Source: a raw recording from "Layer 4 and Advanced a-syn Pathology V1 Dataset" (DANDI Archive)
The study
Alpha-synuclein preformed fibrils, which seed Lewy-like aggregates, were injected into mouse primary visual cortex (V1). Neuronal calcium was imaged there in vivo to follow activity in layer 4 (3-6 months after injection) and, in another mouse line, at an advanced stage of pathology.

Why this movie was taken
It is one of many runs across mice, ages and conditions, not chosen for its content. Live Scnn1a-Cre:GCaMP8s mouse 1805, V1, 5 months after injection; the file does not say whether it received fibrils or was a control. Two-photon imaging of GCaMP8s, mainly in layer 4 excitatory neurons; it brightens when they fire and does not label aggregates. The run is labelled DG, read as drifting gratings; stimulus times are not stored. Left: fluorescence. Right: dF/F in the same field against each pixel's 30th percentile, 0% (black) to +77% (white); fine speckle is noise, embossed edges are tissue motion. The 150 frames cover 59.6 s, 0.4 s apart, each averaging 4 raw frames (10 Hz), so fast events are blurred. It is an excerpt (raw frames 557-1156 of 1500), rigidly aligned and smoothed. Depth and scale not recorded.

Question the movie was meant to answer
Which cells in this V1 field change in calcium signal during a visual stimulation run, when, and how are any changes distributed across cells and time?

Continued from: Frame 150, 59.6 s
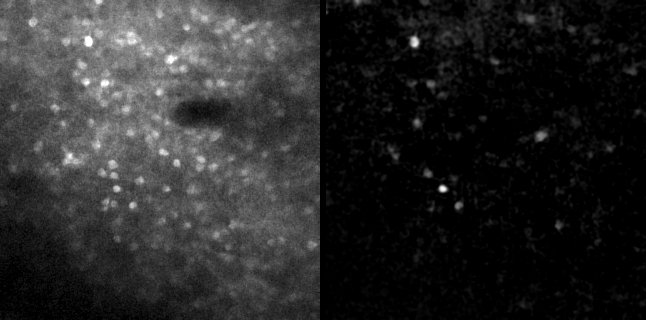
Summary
Layer 4 excitatory neurons normally combine thalamic input with recurrent excitation and local inhibition. Spiking admits calcium, GCaMP8s brightens, and the signal fades as calcium is cleared. Here activity stayed sparse, with about 1-2% of detectable cells above 30% at a time on average, and passed between small, changing sets of cells. One soma beside the vessel dominated at 0 s and faded by about 5 s; others peaked in turn. Some cells stayed active for seconds, notably the lower of a touching pair (about 18-28 s), probably through repeated spiking. Recruitment broadened modestly several times, most clearly near 29.6-30.0, 36.8-38.0 and 42.0-43.2 s, and more weakly at 24.4-24.8 s. Cells often recurred: one between pair and trio at 13.6, 29.6, 33.2 and from 49.2 s, and a soma far above the vessel at 28.0-28.4 s, repeatedly from 46.4 s and at 59.6 s. A jerk at 38.4 s left the tissue probably shifted in depth until about 44 s. Diffuse signal fluctuated by about 5-15% field-wide, the vessel included, probably mostly shared brightness or out-of-focus signal, with local activity on top in places.

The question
The movie answers partly. It shows which somata change and when: scattered cells among many near baseline, with brief, sustained or recurring signals. Frames at 0, 36.0, 47.6 and 59.6 s show largely different active sets. The soma beneath the vessel that was strong at 0 s is active again at 24.8 s and most strongly at 29.2-31.2 s. Neighbours often diverge, and no population-wide wave is visible. About 90% of layer 4 cells respond to gratings in other mice [PMC7092962], so small changing sets could reflect selective tuning; but a spontaneous run from another mouse in this dataset also shows scattered, changing activity, so turnover alone does not show grating drive. The movie cannot link any change to a grating, because stimulus times are missing, or to synuclein, because treatment is unknown. Weak changes during field-wide fluctuations are unreliable, about a dozen cells cannot be called silent between 38.4 and about 44 s, and 0.4 s averaging hides fast timing.

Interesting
1. Touching cells followed separate courses (17.6-26.4 s). This could mean different tuning or net drive. I am confident of the divergence, but not its cause. Repeated gratings with known timing, neuropil subtraction and tuning curves for both cells would test it.

2. A diffuse patch far below the vessel brightened more than the rest of the tissue at 24.8 s (about 21% against 6%) and again from 34.4 to about 38.4 s (up to 33% against 10%), outlasting field-wide drops. It could be local axons and dendrites, or out-of-focus cells, sharing input. I am fairly confident it is local activity. Imaging adjacent depths, with a calcium-independent red marker to track motion, would separate these.

3. The recurring far soma stayed bright in raw fluorescence even when its dF/F was low. It could express more indicator, have raised resting calcium, or fire frequently. The brightness is clear, but the cause is uncertain, and a link to pathology would be a guess. A co-expressed reference fluorophore or lifetime calcium imaging, followed by phospho-synuclein staining of the same cell, would help.

